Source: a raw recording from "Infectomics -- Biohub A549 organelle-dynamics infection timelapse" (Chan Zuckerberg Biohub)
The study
The archive films live A549 human lung adenocarcinoma cells carrying fluorescent reporters, uninfected or infected with Zika or dengue virus, on a combined label-free and light-sheet microscope. With this marker there are 45 dengue fields (five wells) and 9 uninfected fields (one well). Fields of one well can overlap, so they are not independent replicates.

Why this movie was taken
It is one dengue field (MOI 5) of that collection, not chosen for what it shows. Left panel: fluorescence, green = SEC61B (endoplasmic reticulum), magenta = pAL40 (viral infection reporter). From general knowledge, not the record, flavivirus sensors of this kind are anchored in the endoplasmic reticulum and move into the nucleus once cut by the viral protease. Right panel: label-free phase of the same field, one plane. 67 frames, 30 min apart, 3 to 36 h after infection (taking the archive's 'hours post perturbation' as the first frame); 0.227 µm per pixel. Fluorescence is a projection that may not span the cells' whole depth, shown with gamma 0.7; the brightest parts can saturate. Phase is missing in frame 60. No bleaching, drift or focus correction.

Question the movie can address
Do reporter location, endoplasmic reticulum signal and cell shape or number change over time, and if so when and in which cells?

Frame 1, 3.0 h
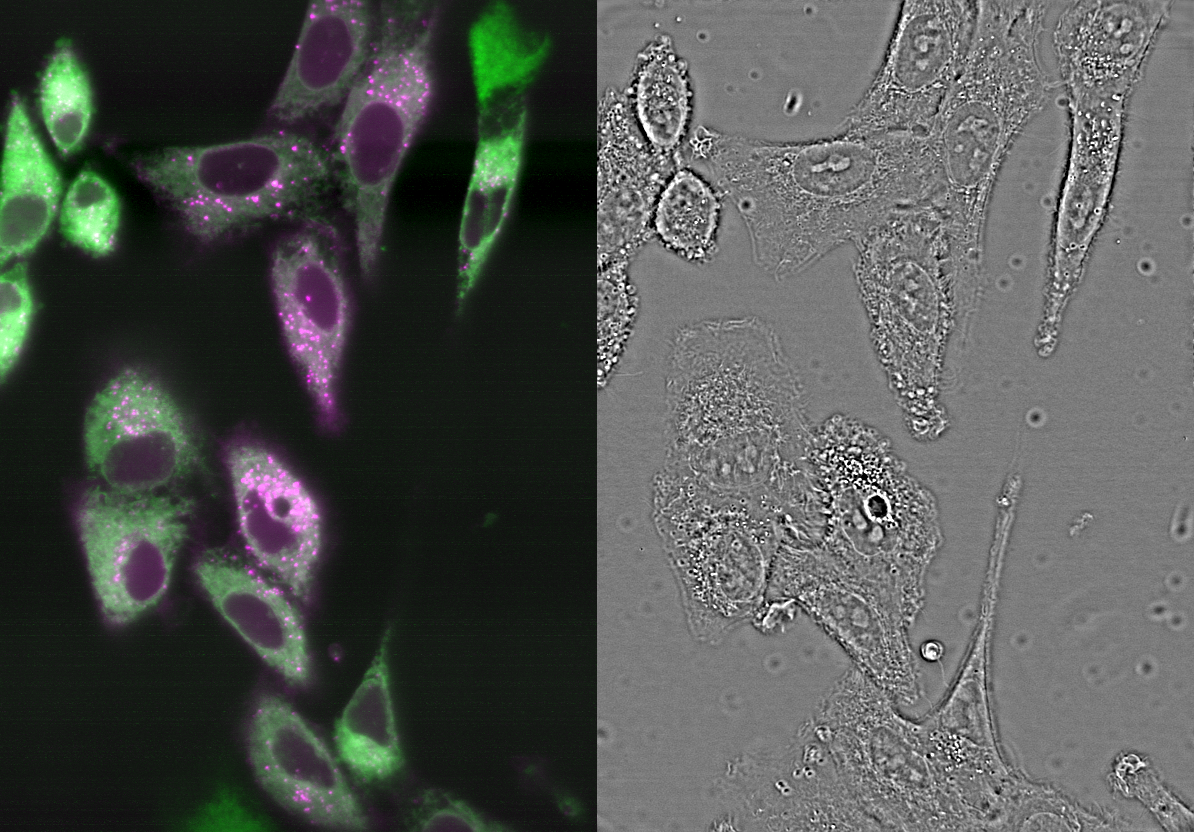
These A549 lung adenocarcinoma cells carry two reporters on the organelle dengue virus depends on. SEC61B, a subunit of the translocon through which new proteins enter the endoplasmic reticulum (ER), marks that membrane network. From other work, dengue enters by endocytosis, its genome is translated into a polyprotein at the ER, and the viral protease NS2B-NS3 cuts that polyprotein while ER membranes are remodelled into replication sites. If pAL40 works like related sensors, the same protease would free it to enter the nucleus, so nuclear gain would report viral protein activity rather than entry.

At 3 h the cells appear to be at or near baseline. SEC61B fills the cytoplasm, densest around nuclei and thinner at the edges, but its level differs greatly between cells, probably from unequal expression. pAL40 shows a diffuse cytoplasmic pool plus bright puncta, perhaps lysosomes or reporter aggregates, while nuclei hold only a weak signal that could be leak or out-of-focus light. No nucleus clearly exceeds its cytoplasm, as expected before much protease accumulates.

Most cells are spread or spindle-shaped, with intact nuclei and visible nucleoli. One puncta-rich cell has a large vacuole beside its nucleus that excludes both reporters; this early, it cannot be attributed to infection.

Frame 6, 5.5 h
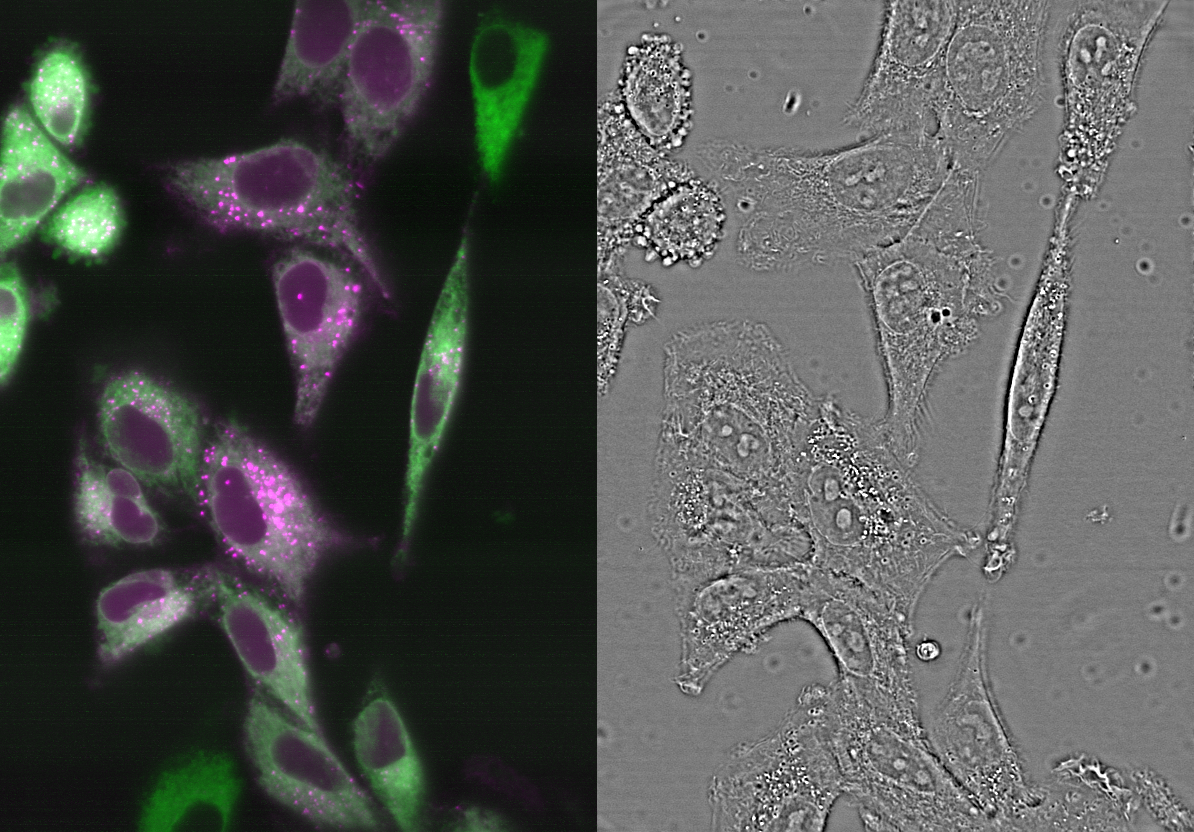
The cells are still cycling and migrating, with no clear sign of viral protease activity. One cell of the stacked pair below the centre divided: its nuclear outline was lost by 3.5 h, so SEC61B-marked ER filled the cell body, and by 4 h two daughters had formed. They are now flattening out; the upper keeps a two-lobed nucleus while the lower one's has drawn into a smooth bean, as nuclei reshape after mitosis. Neither nucleus brightens with pAL40, so envelope breakdown alone does not load it, and in uninfected fields daughters also rebuild dark nuclei.

Elsewhere pAL40 stays in puncta and cytoplasm, with no nucleus clearly gaining signal. The large vacuole broke up into smaller ones and vanished from fluorescence by 4 h while its cell spread, suggesting a transient endosomal or macropinocytic compartment rather than lasting damage.

The spindle-shaped cell crawled away from its SEC61B-bright neighbour. The compact SEC61B-bright cells at the edge grew more blebbed, perhaps from stress or weak adhesion; infection cannot be inferred.

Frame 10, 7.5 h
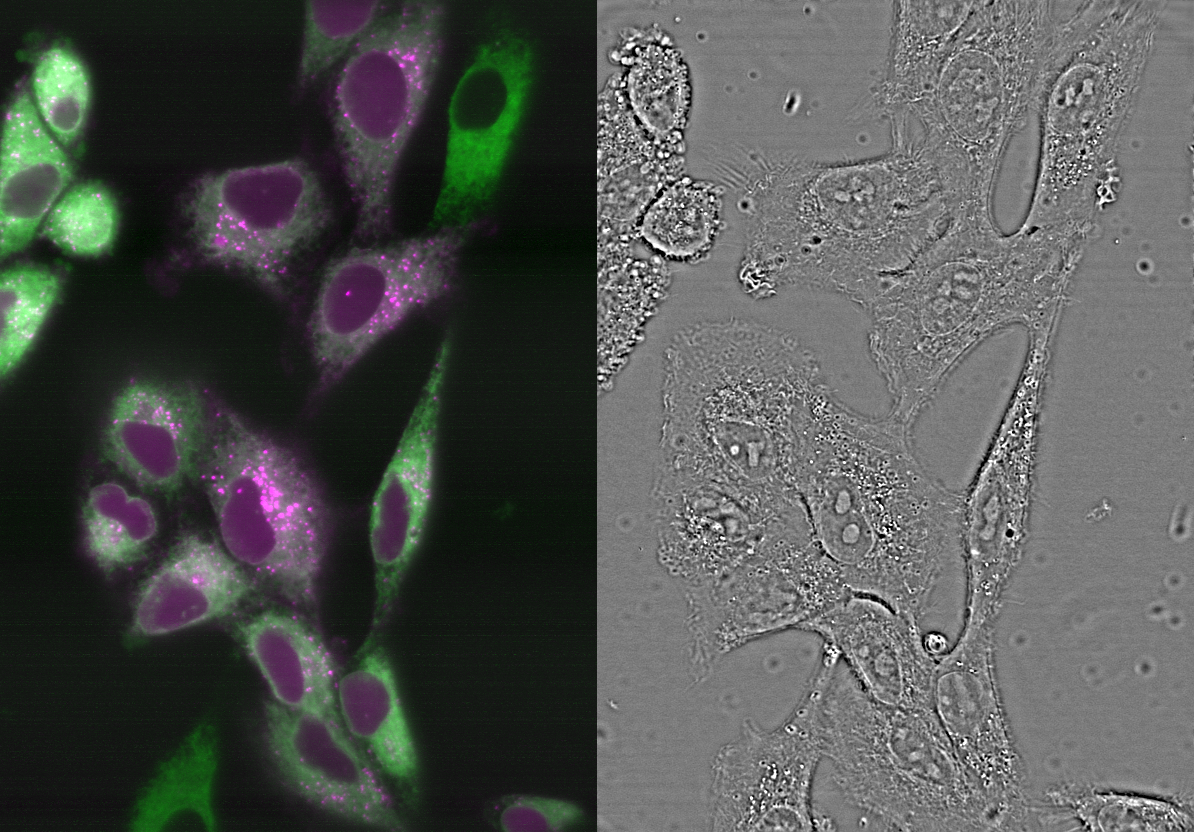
Viral protease may just be becoming detectable, while the cells mainly migrate and remake contacts. Nuclear pAL40 rises by about a fifth to a third between 6 and 7.5 h in several cells, including the puncta-rich one, the cell below it and the upper cell of the stacked group, while others have not moved. The median ratio of nuclear to surrounding reporter goes from about 0.6 to 0.8, but stays near 0.5–0.6 in uninfected fields. The SEC61B-bright cell with almost no pAL40 keeps a dark nucleus, so the rise is not bleed-through; such a cell would report infection poorly. In two cells one pAL40 spot stays with the nucleus throughout, perhaps an aggregate in it or against its envelope.

The spindle cell's front end reaches the neighbour below by 6.5 h, and its nucleus shifts that way, briefly narrowed at 6 h. The SEC61B-bright cell then draws its long tail back and meets a puncta-bearing neighbour. Another puncta-bearing cell pulls its ER in around the nucleus by 7.5 h, leaving retraction fibres.

The small, probable daughter cell keeps its bilobed nucleus, which weakens the idea of brief post-mitotic reshaping. The compact cells still bleb, but none visibly dies.

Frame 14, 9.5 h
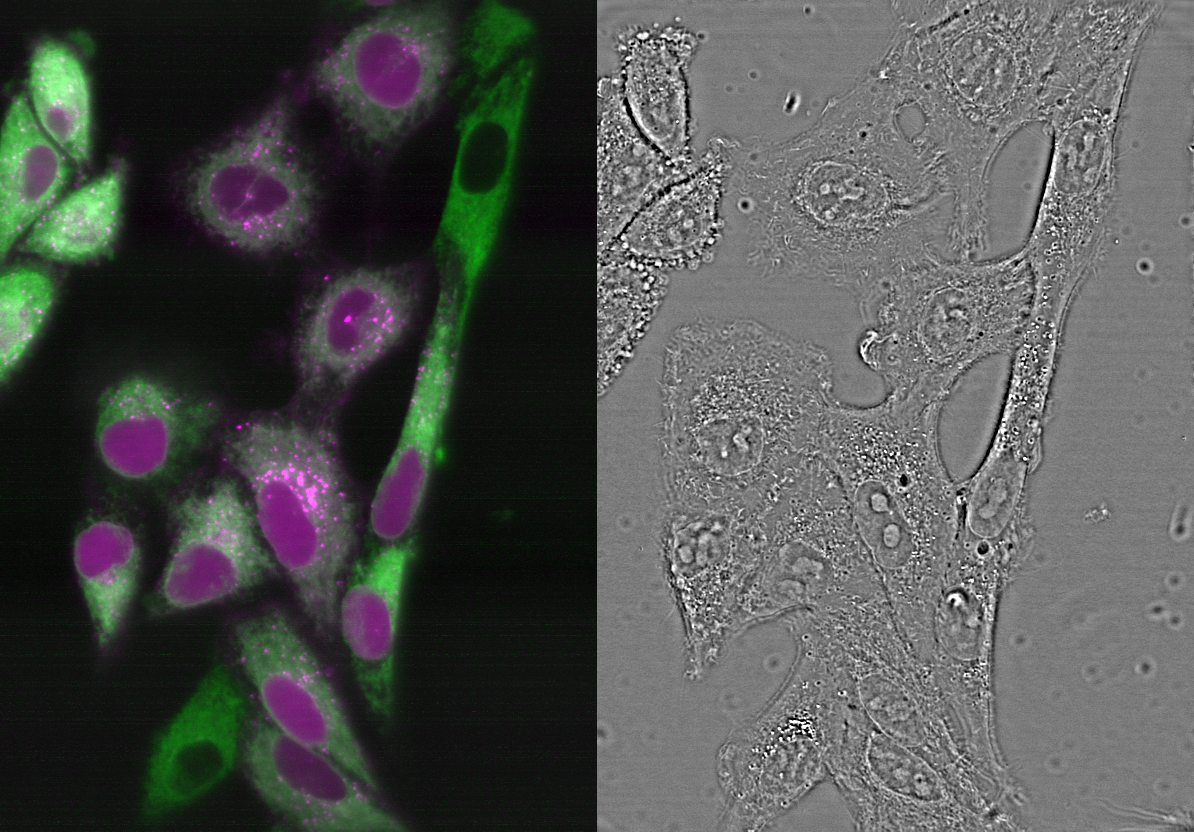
The cells are now moving pAL40 into their nuclei, and viral cleavage is the leading explanation. Between 7.5 and 9.5 h nuclear signal rises by about 30–75% in the spindle cell, the puncta-rich cell, the cells below it and several others, while the cytoplasmic pool only starts to fade in a few of them. The median nuclear signal now just exceeds that of the surrounding ER. Uninfected fields at the same times stay near 0.6, which argues against slow reporter build-up or a focus change. In another dengue sensor of this design, nuclear entry also began about 8 h after infection (PMC9640912). The two SEC61B-bright cells with little pAL40 keep dark nuclei, so bleed-through is unlikely.

The small cell's two-lobed nucleus compacts by 9 h and is nearly round by 9.5 h, so slow post-mitotic reshaping is again plausible. Two puncta-bearing cells show clefts across their nuclei at 9.5 h. One contains the persistent spot, suggesting it lies in an envelope fold.

A lower SEC61B-bright cell rounds up by 8.5 h and respreads by 9 h with its nucleus intact, so it did not divide. One compact edge cell also flattens, arguing against progressive death.

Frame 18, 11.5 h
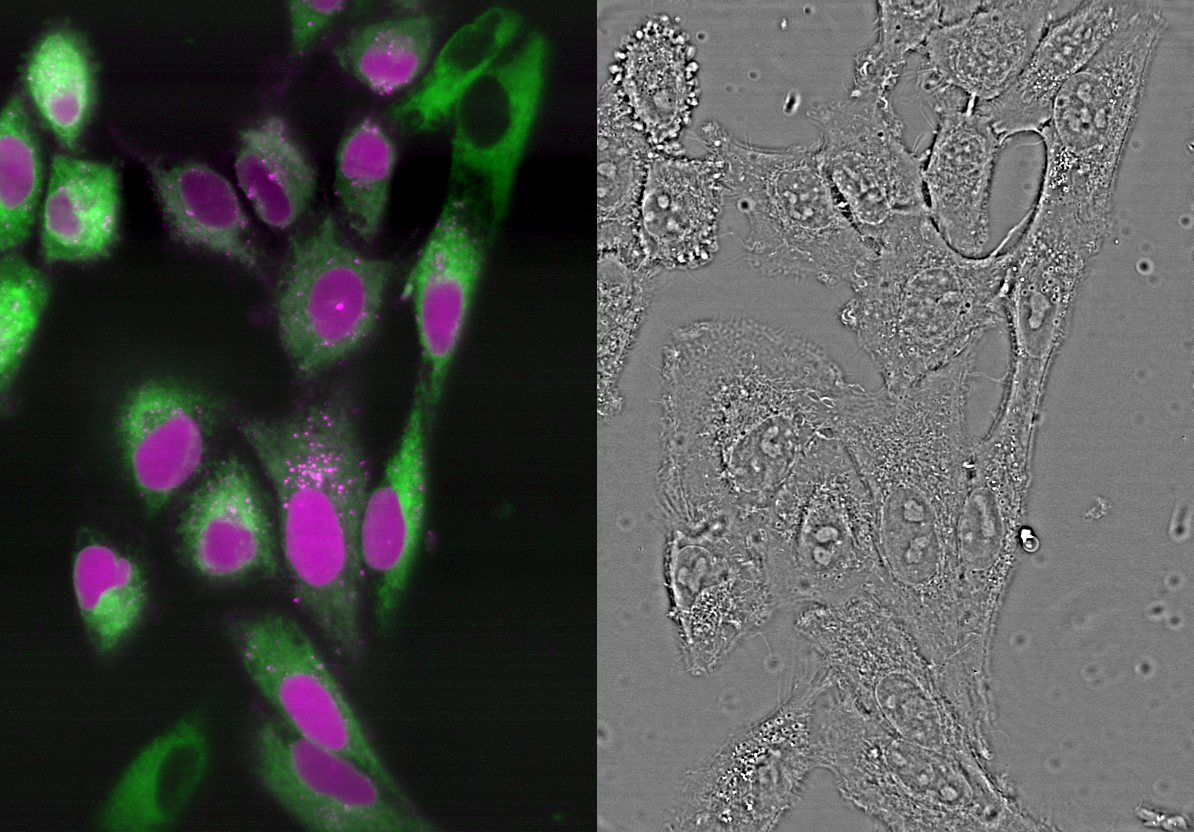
Viral protease best explains the nuclear pAL40: nuclear signal keeps climbing in most reporter-bearing cells, especially the puncta-rich cell and the pair below it, while their diffuse cytoplasmic pool fades by about a third or more. The median nucleus now carries nearly twice the signal of its ER, whereas uninfected fields stay at about 0.4–0.6. Net transfer fits cleavage better than reporter build-up, and the near-synchronous rise fits MOI 5; a protease-dead control would settle it. pAL40-poor cells keep dark nuclei, and many puncta persist, perhaps as a pool the protease cannot reach.

Cells still divide. The upper cell with the cleft nucleus loses its phase nuclear outline by 10.5 h and becomes two rounded daughters by 11 h, which respread with nuclei by 11.5 h. Its cleft was therefore probably a prophase envelope fold. The cell above it rounds by 11 h and probably also divides, since two similar cells flank its position at 11.5 h. Their nuclei hold pAL40, unlike those of uninfected daughters, so envelope reassembly alone would not explain it.

The other cleft disappears by 10 h while its spot remains, weakening my envelope-fold explanation and favouring a nuclear aggregate.

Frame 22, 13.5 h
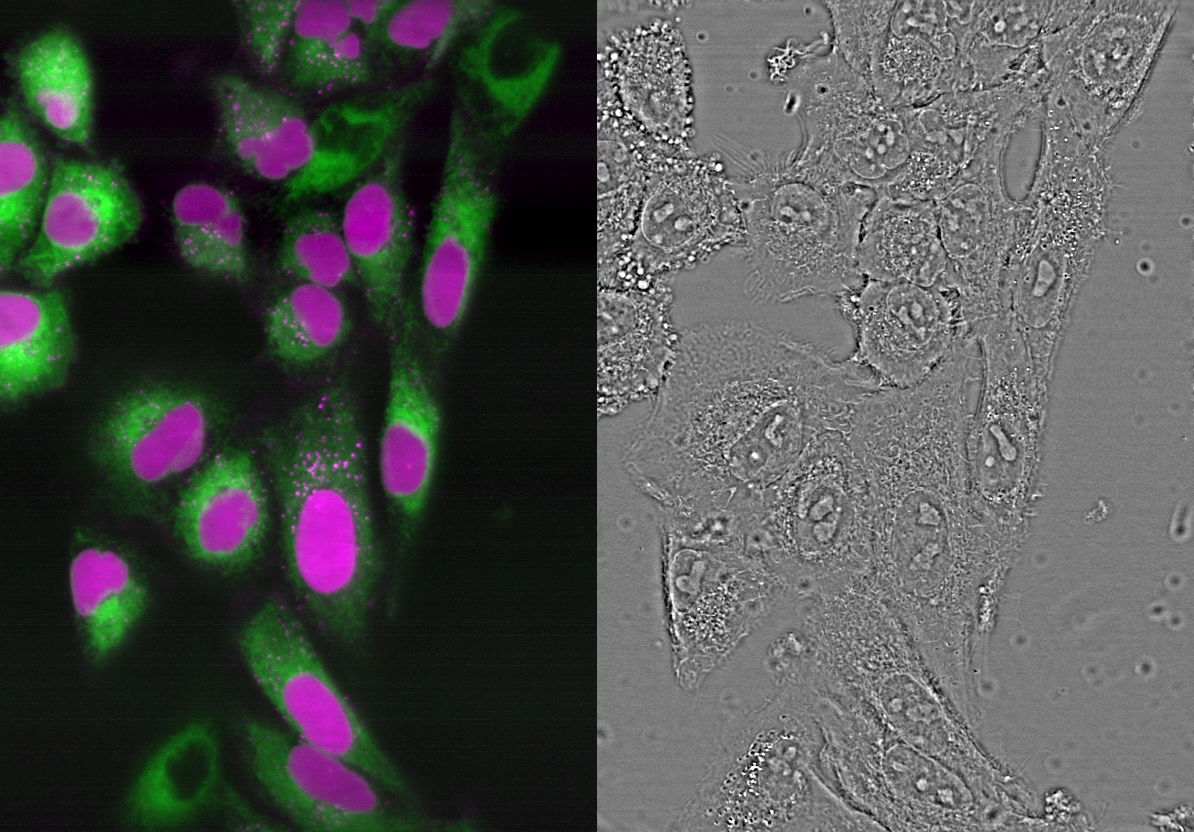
The nuclear pAL40 pool behaves as soluble, importable protein rather than ER-anchored reporter. The cell that carried the persistent spot shows a clefted nucleus at 12 h, then pinches in two by 12.5 h, when a dim diffuse pool and scattered puncta fill both halves. By 13 h both daughters have concentrated pAL40 in re-formed nuclei, and these brighten further by 13.5 h. Such rapid re-import fits reporter already freed, probably by viral protease; uninfected cells rebuild dark nuclei after division, so an ordinary soluble baseline pool is unlikely to suffice. Mitosis still completing suggests infection has not blocked the cycle here.

The spot vanishes from the nucleus as the cleft forms, while puncta line its edge, so my nuclear-aggregate idea weakens; a vesicle cluster in an envelope groove is again plausible.

Non-dividing cells keep gaining nuclear signal, by about a fifth in the puncta-rich cell and the one below it but little in others; a compact SEC61B-bright cell at the edge that had lagged also gains. The pAL40-poor cells keep dark nuclei. Two upper cells' nuclei become lobed, perhaps from crowding. SEC61B shows no clear ER reorganisation, and no cell visibly dies.

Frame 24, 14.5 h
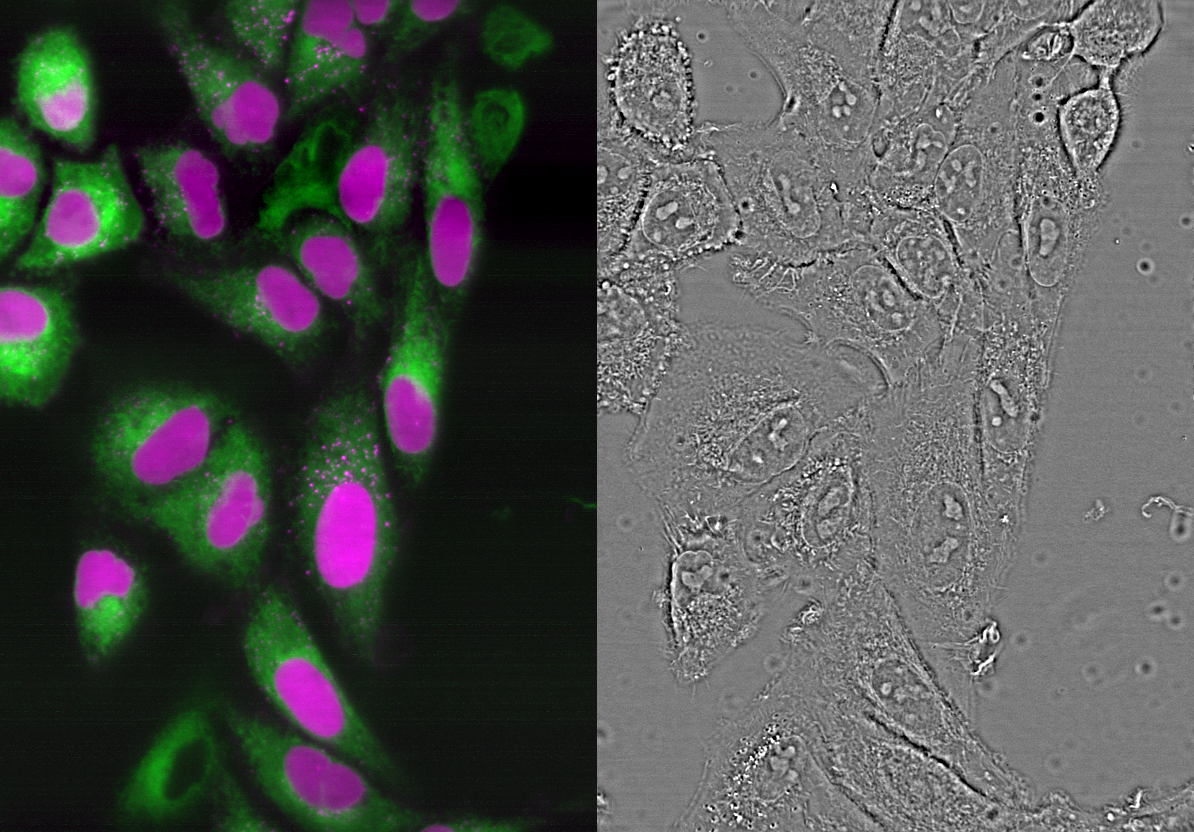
The infected culture still supports mitosis, now probably in a pAL40-poor cell at the upper edge. Its dark nucleus is visible at 13.5 h, SEC61B-marked ER fills much of that space at 14 h, and by 14.5 h two compact bodies joined by a narrow neck occupy its place. This fits envelope breakdown followed by cytokinesis, though a rounded neighbour arriving is not excluded. Neither body gains a pAL40-bright centre, so mitosis does not create nuclear signal where little reporter exists.

Reporter release is slowing but not finished: nuclear pAL40 still rises by roughly 5–15% over this hour in the puncta-rich cell, the cell below it and the cell trailing the spindle cell, and none is saturated yet. The compact upper-left cell shows a larger, clearer pAL40 nucleus, consistent with delayed cleavage or with its nucleus becoming less covered by ER.

The recent daughters stay nuclear-positive and respread, one extending a broad protrusion. Another cell beside the puncta-rich one flattens, and its SEC61B thins as the ER spreads, which need not mean ER loss.

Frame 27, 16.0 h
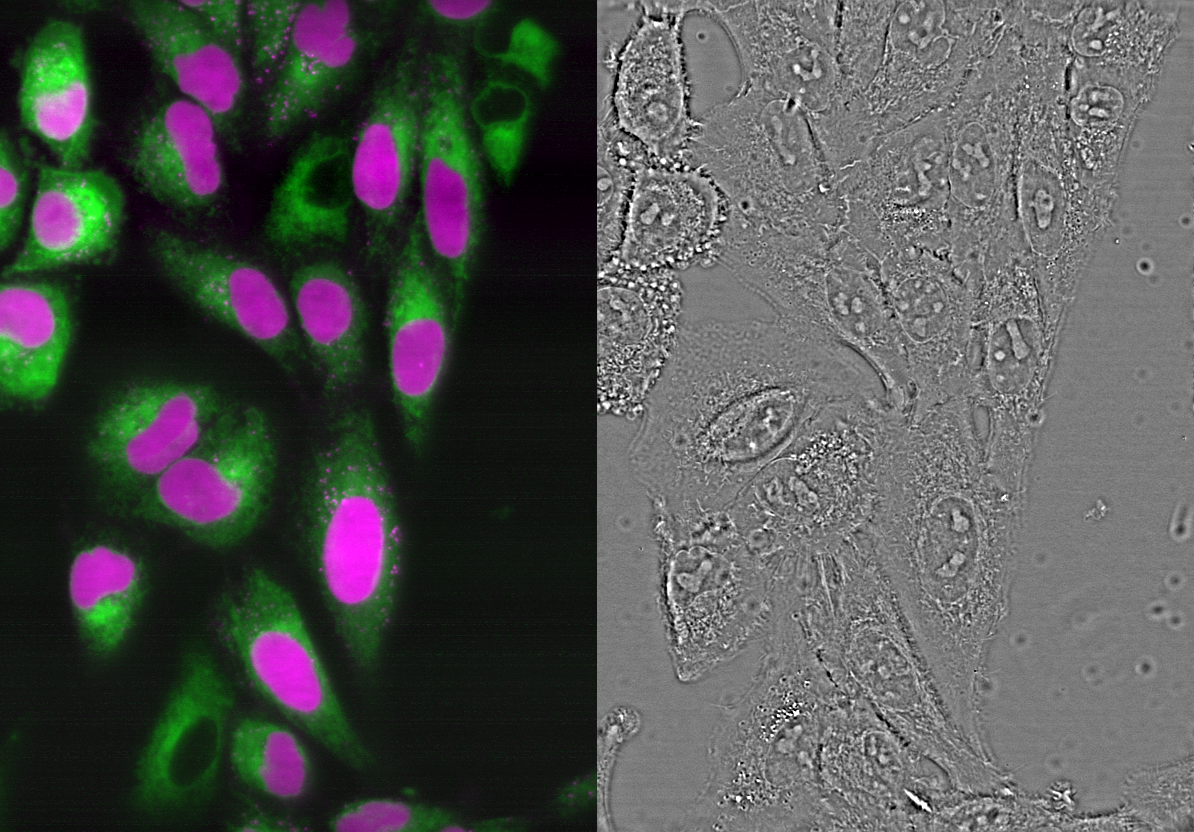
The infected culture keeps dividing. The reporter-bearing cell at the lower edge has an interphase-like nucleus at 14.5 h, but by 15 h it has rounded up on retraction fibres as a constricted, two-lobed body, its pAL40 dim and spread through the cell. By 15.5 h a nucleus full of pAL40 sits in a respreading cell there, with another at the lower margin that is probably its sister, though neighbours crowd that edge. The dimness at 15 h probably combines dilution after envelope breakdown with cell height beyond the projection. Re-import within 30 min again points to soluble reporter, not fresh cleavage.

The upper-edge pair flattens by 15 h, and both cells show nuclei in phase without pAL40 gain, strengthening the division reading.

Elsewhere nuclear pAL40 creeps up by about a tenth in the brightest cells, and the puncta-rich nucleus approaches the display limit. That cell shows fewer, dimmer puncta, perhaps cleared or moved out of focus. In the left-centre pair beside it, one nucleus acquires a deepening crease as its neighbour's nucleus moves against it; either crowding or early prophase could explain it. SEC61B shows no clear ER reorganisation, and no cell visibly dies.

